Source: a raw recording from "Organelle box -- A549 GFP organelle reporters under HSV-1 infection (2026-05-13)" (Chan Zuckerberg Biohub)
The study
Live A549 human lung adenocarcinoma cells, each well carrying one GFP-tagged organelle marker, were left uninfected or infected with mCherry-tagged herpes simplex virus 1 (HSV-1) at MOI 3 and imaged by spinning-disk confocal.

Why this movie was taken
It is one field of an uninfected control well (A3), for comparison with infected well B3. The archive images many fields and markers; this field was not chosen for an event. Top left: GFP-tagged LAMP1 (lysosome marker), maximum projection that may not span the cells' whole depth. Top right: label-free phase reconstructed from brightfield, one plane. Bottom left: viral mCherry channel, one plane; no virus was added here. Bottom right: Hoechst (DNA), one plane. Eight frames, 3 h apart, from 0 to 21 h after virus was added to the infected wells; 0.352 µm per pixel. Fluorescence is shown at fixed contrast with gamma 0.7, and bright parts can saturate. Bleaching, drift and focus are uncorrected. Cells can move, divide or detach unseen between frames, and fields of one well may overlap and are not independent replicates.

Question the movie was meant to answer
Without infection, do the LAMP1 signal, cell shape, cell number and nuclei change over 21 h, and if so how?

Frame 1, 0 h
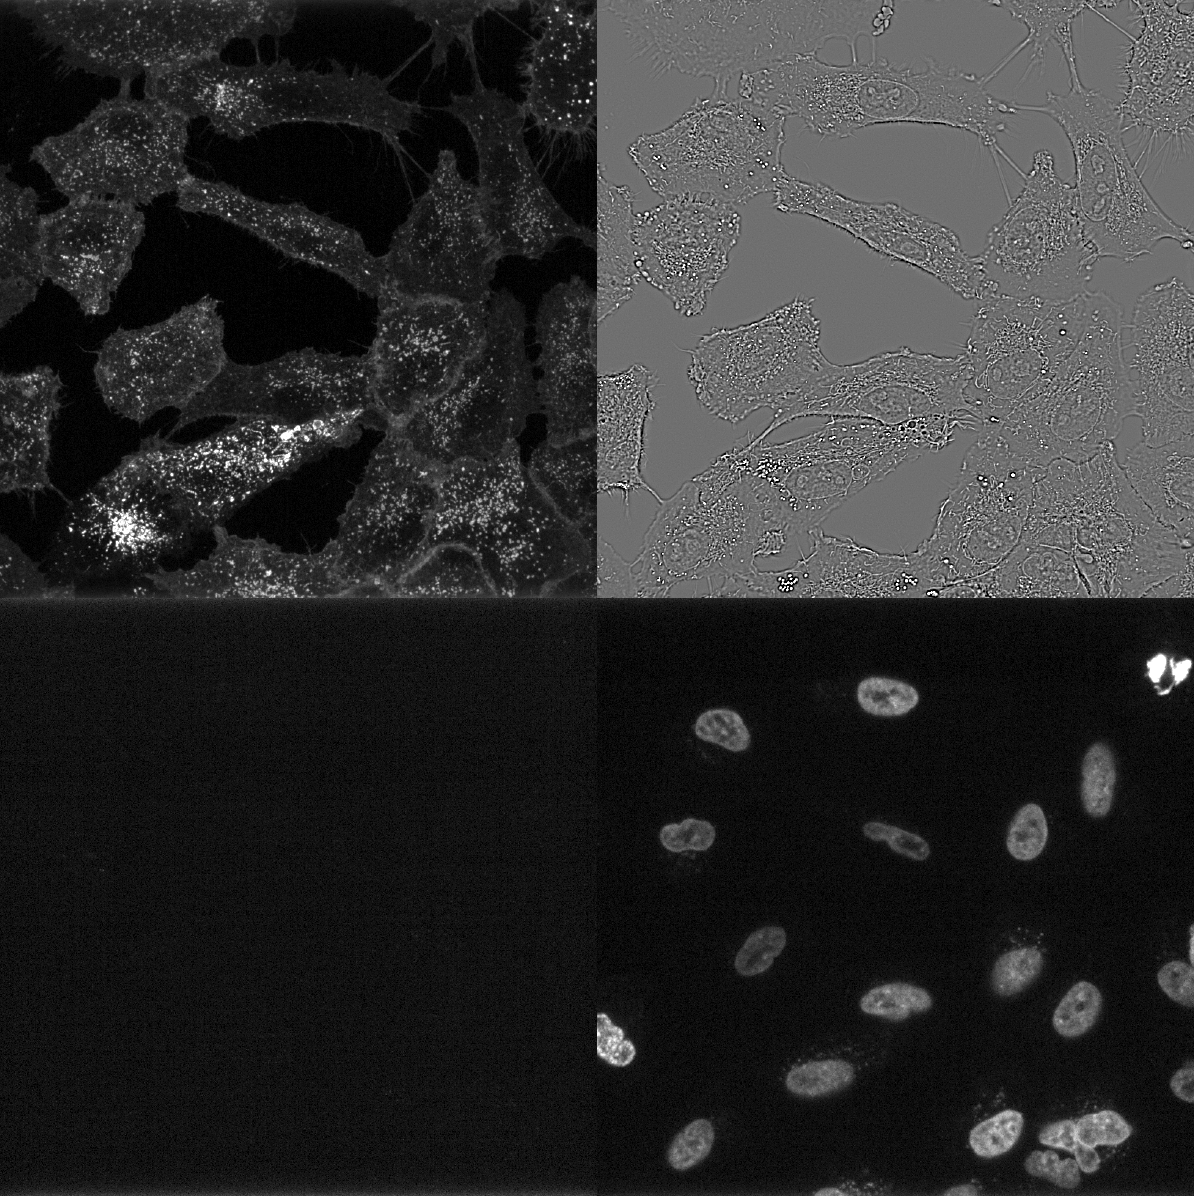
These A549 cells are in ordinary subconfluent growth, spread flat, touching in places and leaving about a quarter to a third of the substrate bare for movement and division. LAMP1 is a heavily glycosylated protein of the late endosome and lysosome membrane. Newly made LAMP1 can reach lysosomes directly or via the plasma membrane [PMC11809577], while motors carry lysosomes along microtubules between the periphery and the nucleus.

Here LAMP1-GFP marks scattered puncta in every cell, plus a fainter outline extending into fine protrusions, so some tagged protein is at the cell surface, perhaps increased by overexpression. Two neighbouring cells are far brighter, one with a dense cluster of lysosomes; differing transgene expression probably explains the brightness.

Most nuclei are smooth interphase ovals with dark nucleoli, but several are lobed or pinched, and one group looks multilobed or micronucleated, as is common in cancer lines. One cell near the edge has intensely condensed DNA in two masses joined by a thin arc; saturation leaves division and apoptosis both possible. Faint Hoechst puncta beside some nuclei mostly coincide with LAMP1 puncta, so they are probably dye trapped in lysosomes rather than mitochondrial DNA.

The mCherry channel is empty, as expected without virus. The experiment now asks how far lysosomes, shape, number and nuclei drift on their own, the baseline for judging HSV-1 effects.

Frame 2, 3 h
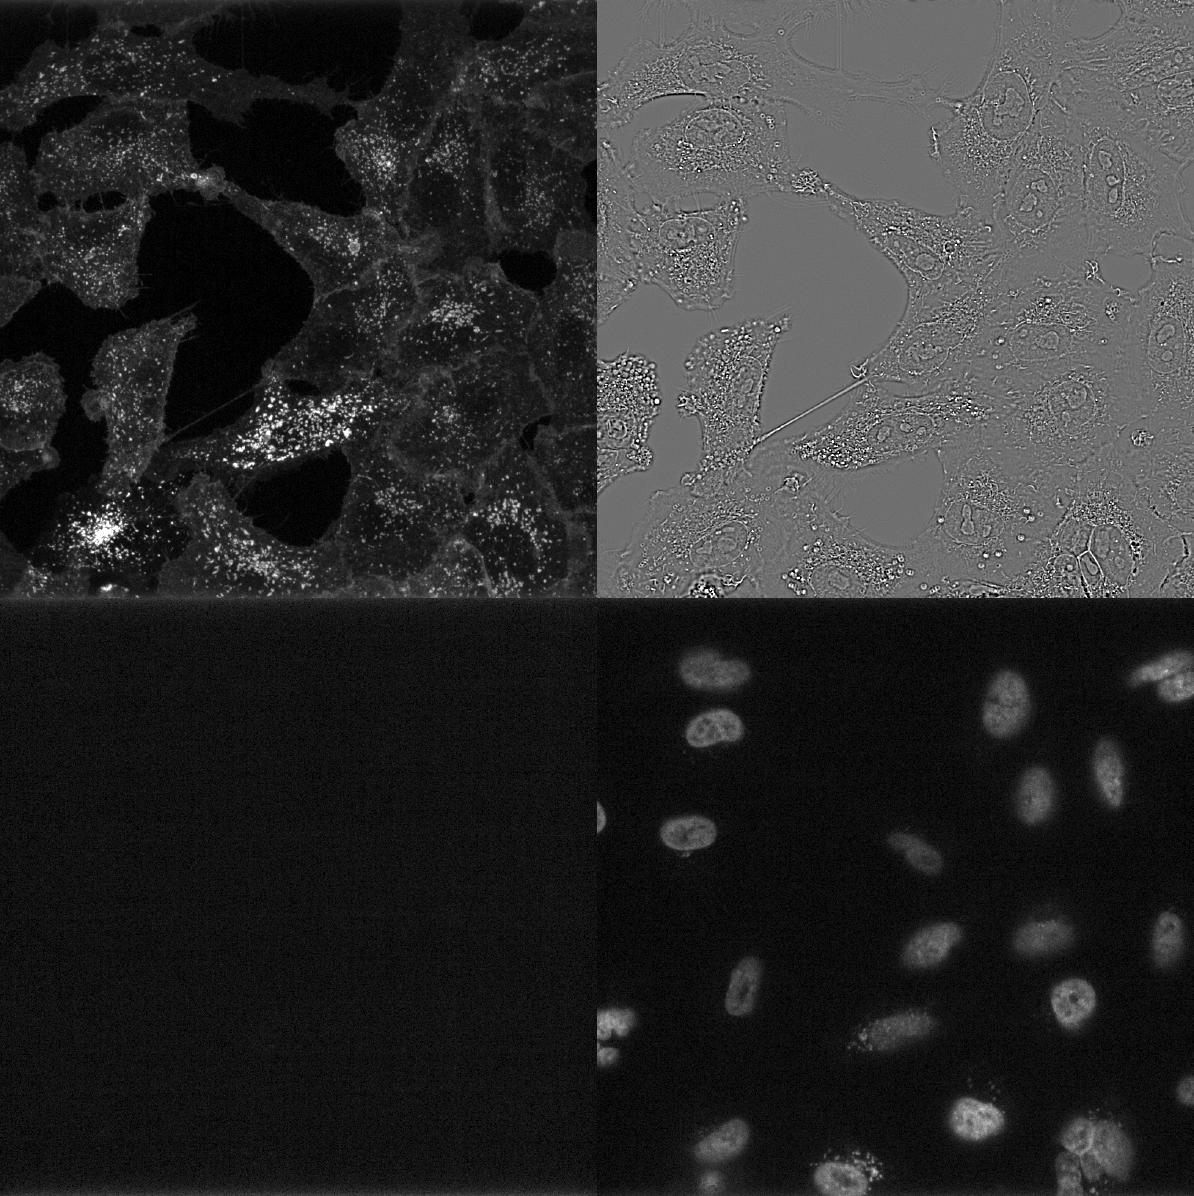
The cells are crawling and respreading, as motile A549 cells do without infection. The right-hand group has tightened into a nearly continuous sheet, while some cells to its left have pulled apart. A taut, thin strand probably marks a stretched contact or retraction fibre. The middle spindle-shaped cell has broadened at one end and narrowed to a tail at the other.

The cell with intensely condensed DNA is gone; two ordinary-looking nuclei lie side by side near its position, in flat cells. This favours mitosis over apoptosis, with the earlier spiky margin probably retraction fibres, but a 3 h gap cannot prove these are its daughters.

LAMP1 still marks scattered or juxtanuclear lysosomes. The two bright cells have separated, and one now carries coarser puncta, perhaps from fusion or clustering. Hoechst specks persist there too, compatible with dye-loaded lysosomes. One previously bilobed nucleus now looks smoothly oval, from reshaping or rotation; softer nuclei elsewhere partly reflect focus. Overall nuclear number is similar, and mCherry remains absent.

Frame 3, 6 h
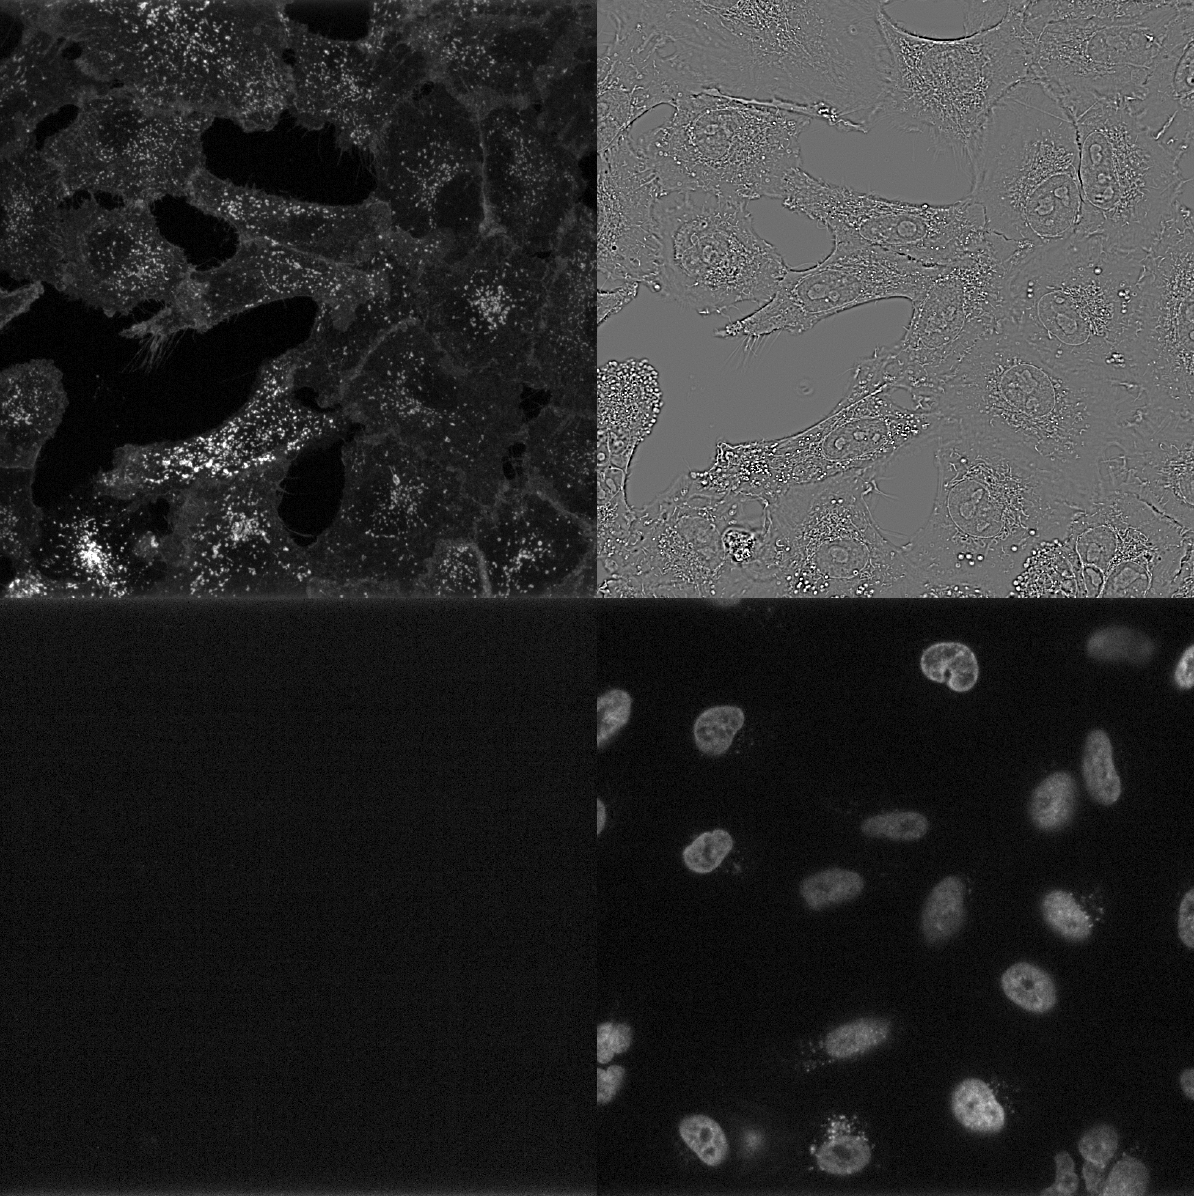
Migration dominates this interval. The isolated cell left of the central gap has probably crawled about 47 µm to join the sheet: its former position is bare, and a cell of similar size, with an equally dim nucleus, now sits at the sheet's edge with fine fibres trailing back toward that site. The taut strand is gone. The gap near the top has narrowed as neighbouring cells spread across it. Nuclear number stays similar and no mitotic figure is visible, so better coverage here reflects movement and spreading more than division.

The coarse-lysosome cell now holds mostly finer LAMP1 puncta, so its earlier coarsening was not progressive; fission or dispersal of clusters could explain this. The other bright cell keeps its juxtanuclear cluster. Hoechst specks again coincide with LAMP1 puncta, most densely in two juxtanuclear clusters, which favours lysosomal dye over mitochondrial DNA. Beside the clustered-lysosome cell, a compact granular body with blurred Hoechst signal may be an apoptotic remnant, on the cells or engulfed. mCherry remains absent.

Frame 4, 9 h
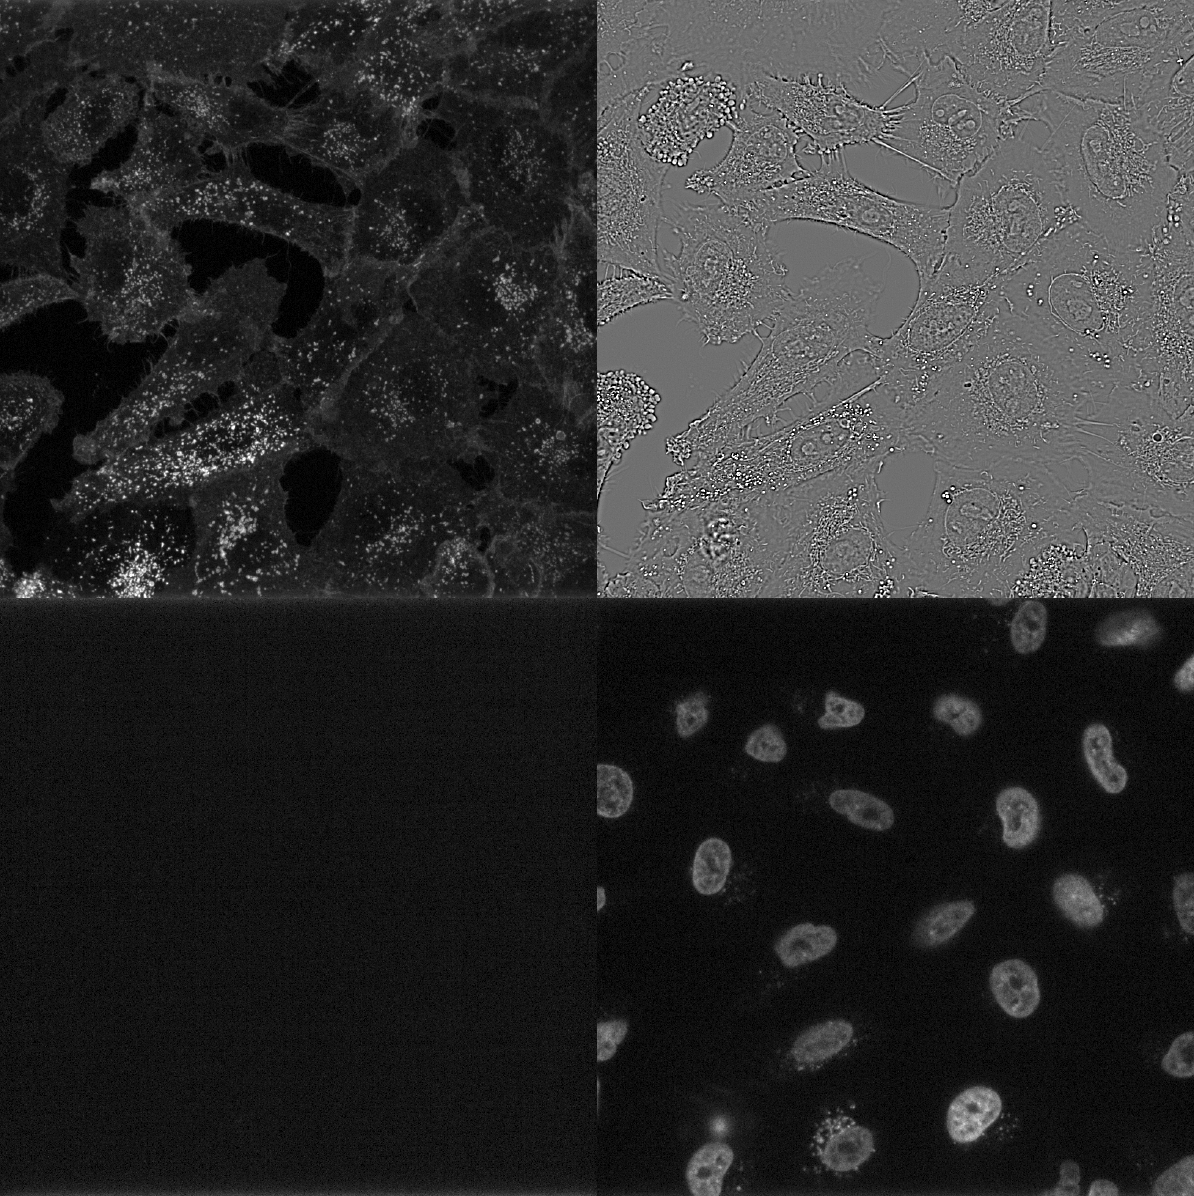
The sheet is still closing overall while it rearranges locally: cells now cover roughly 90% of the field, more than at 6 h, although some contacts are breaking. The cell that had joined the sheet's left edge has moved about 22 µm across the central gap, judged by its nucleus, and now lies beside the bright fine-puncta LAMP1 cell. Its broad lamella helps fill old space while a smaller gap is left behind it. Higher up, contacts have pulled apart, leaving comb-like retraction fibres where adhesions held.

Three small, somewhat irregular nuclei now occupy the upper left, where one larger nucleus lay inside the field before. Unseen division could supply some, but cells entering from outside fit too. One belongs to a compact, granular cell with weak LAMP1-GFP; contraction or stress is possible, and its granules need not be lysosomes.

Lysosomes remain punctate, with juxtanuclear clusters moving with their cells. The suspected apoptotic remnant keeps its blurred Hoechst signal and now sits over the clustered-lysosome cell, so attachment or engulfment remains plausible. mCherry remains absent.

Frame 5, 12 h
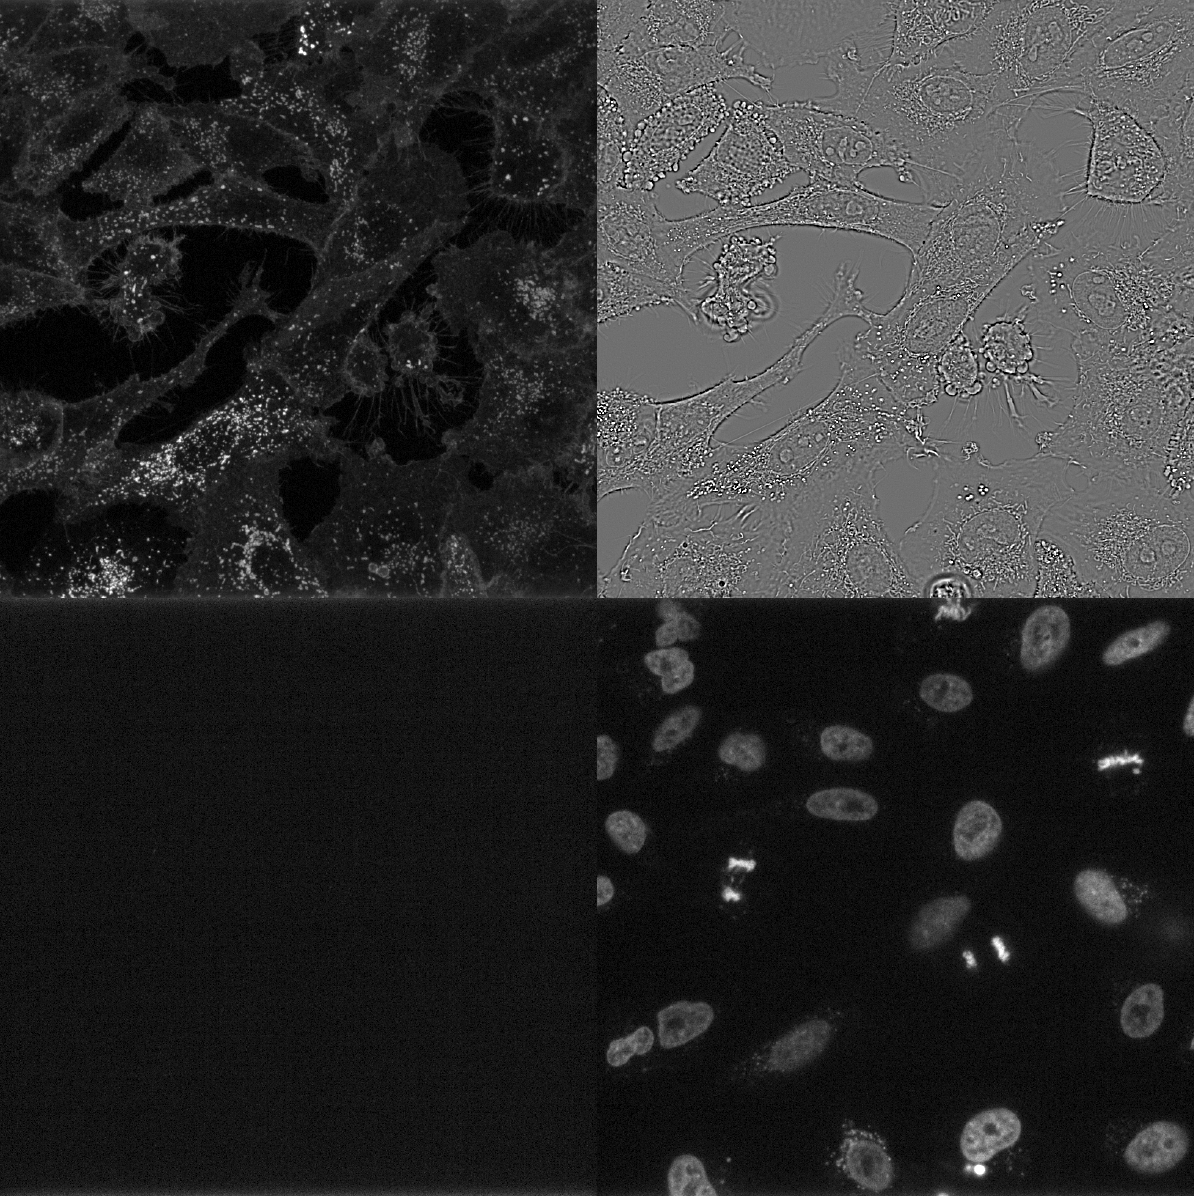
The sheet has entered a burst of division: four cells now hold condensed mitotic chromosomes. One has a nearly aligned metaphase plate, with a small chromatin piece off it. Two have separated their DNA into masses about 11 µm apart, and their blebbing bodies are pinching or already two-lobed, so they are in late anaphase or telophase with cytokinesis under way. A fourth condensed mass is cut by the top edge, so its stage is unclear. Each of the three in full view lies near an interphase nucleus seen at 9 h, its probable parent. Faint Hoechst strands between one pair could be chromatin bridges or lagging DNA, but LAMP1 puncta crowd the same midzone, so dye-loaded lysosomes are an equally good reading; unequal mass sizes may only reflect the single plane.

Mitotic rounding has opened gaps, and surface LAMP1 outlines the retraction fibres left on the substrate. LAMP1 puncta persist in the dividing cells.

The gap-crossing cell has probably reversed about 50 µm, trailing a long tail. The granular upper-left cell persists with a smoother nucleus, weakening the stress reading. The earlier suspected remnant is no longer evident; new compact DNA beads near the lower edge may be apoptotic debris. mCherry remains absent.

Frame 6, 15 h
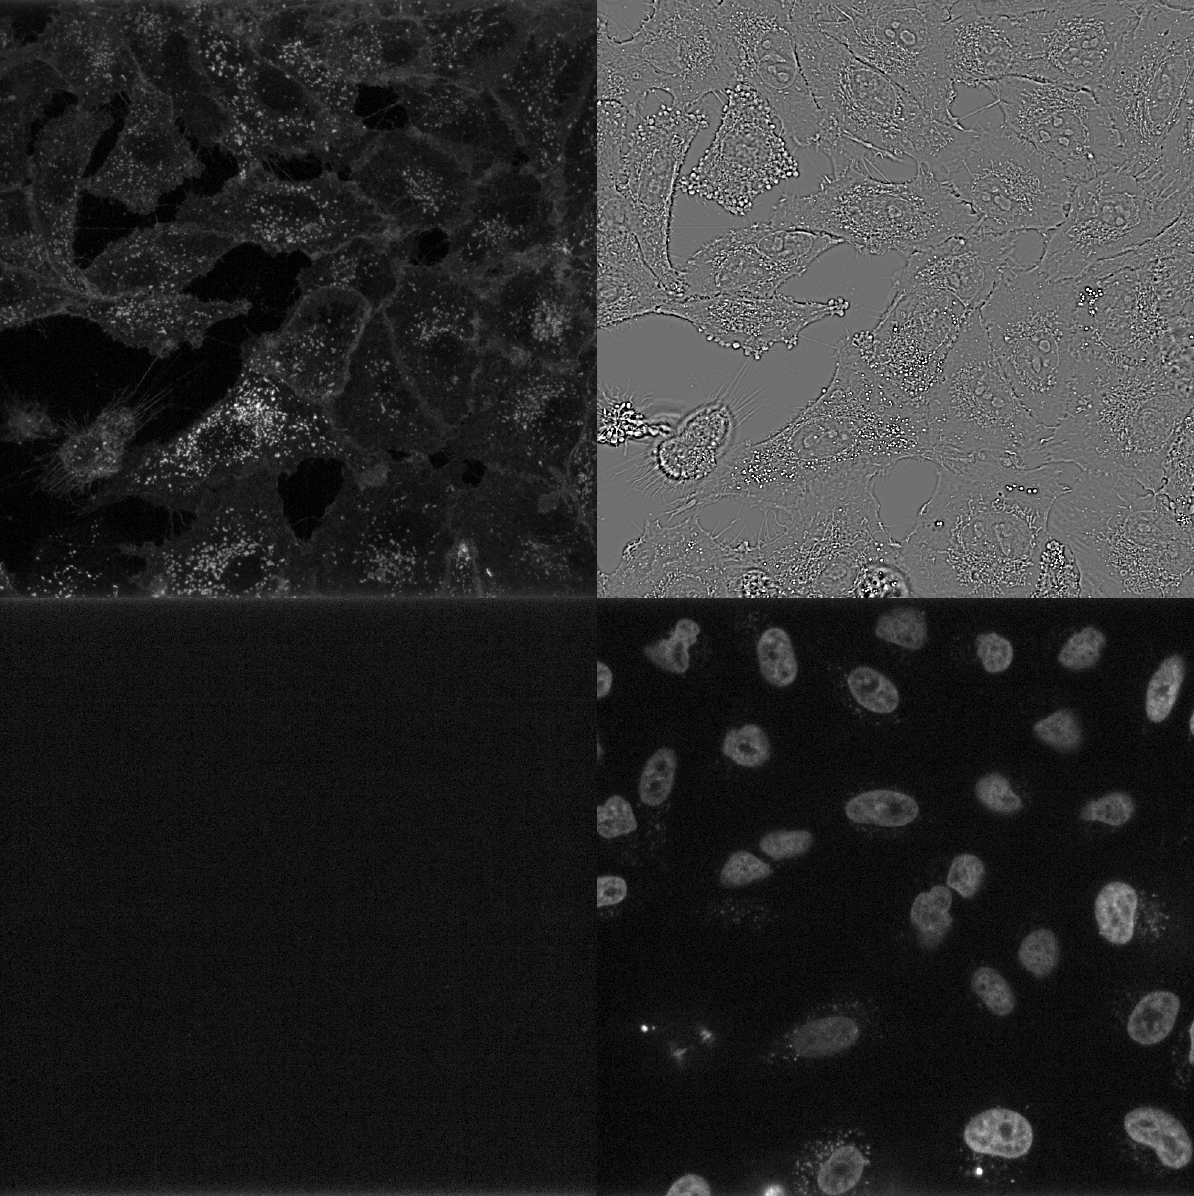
The cells are completing the mitoses seen at 12 h, and their daughters are respreading. The two late-anaphase/telophase cells are each replaced by a pair of small nuclei with decondensed chromatin, in flat cells, showing rapid mitotic exit and re-adhesion. Several small nuclei near the former metaphase plate probably include its daughters, and other small nuclei lie near where the condensed mass met the top edge. Division therefore probably contributes to the higher nuclear count, alongside entry from outside, and the right side is now almost continuously covered.

The gap-crossing cell has probably withdrawn its tail and rounded to divide: a two-lobed cell with retraction fibres lies near its old nucleus, containing two blurred DNA masses about 12 µm apart. Its neighbour's bilobed nucleus is replaced by a shrunken, granular body beside a compact DNA bead, suggesting apoptosis, though rounding out of focus is possible.

LAMP1 remains punctate, including in the probable daughters, with no field-wide redistribution. mCherry remains absent.

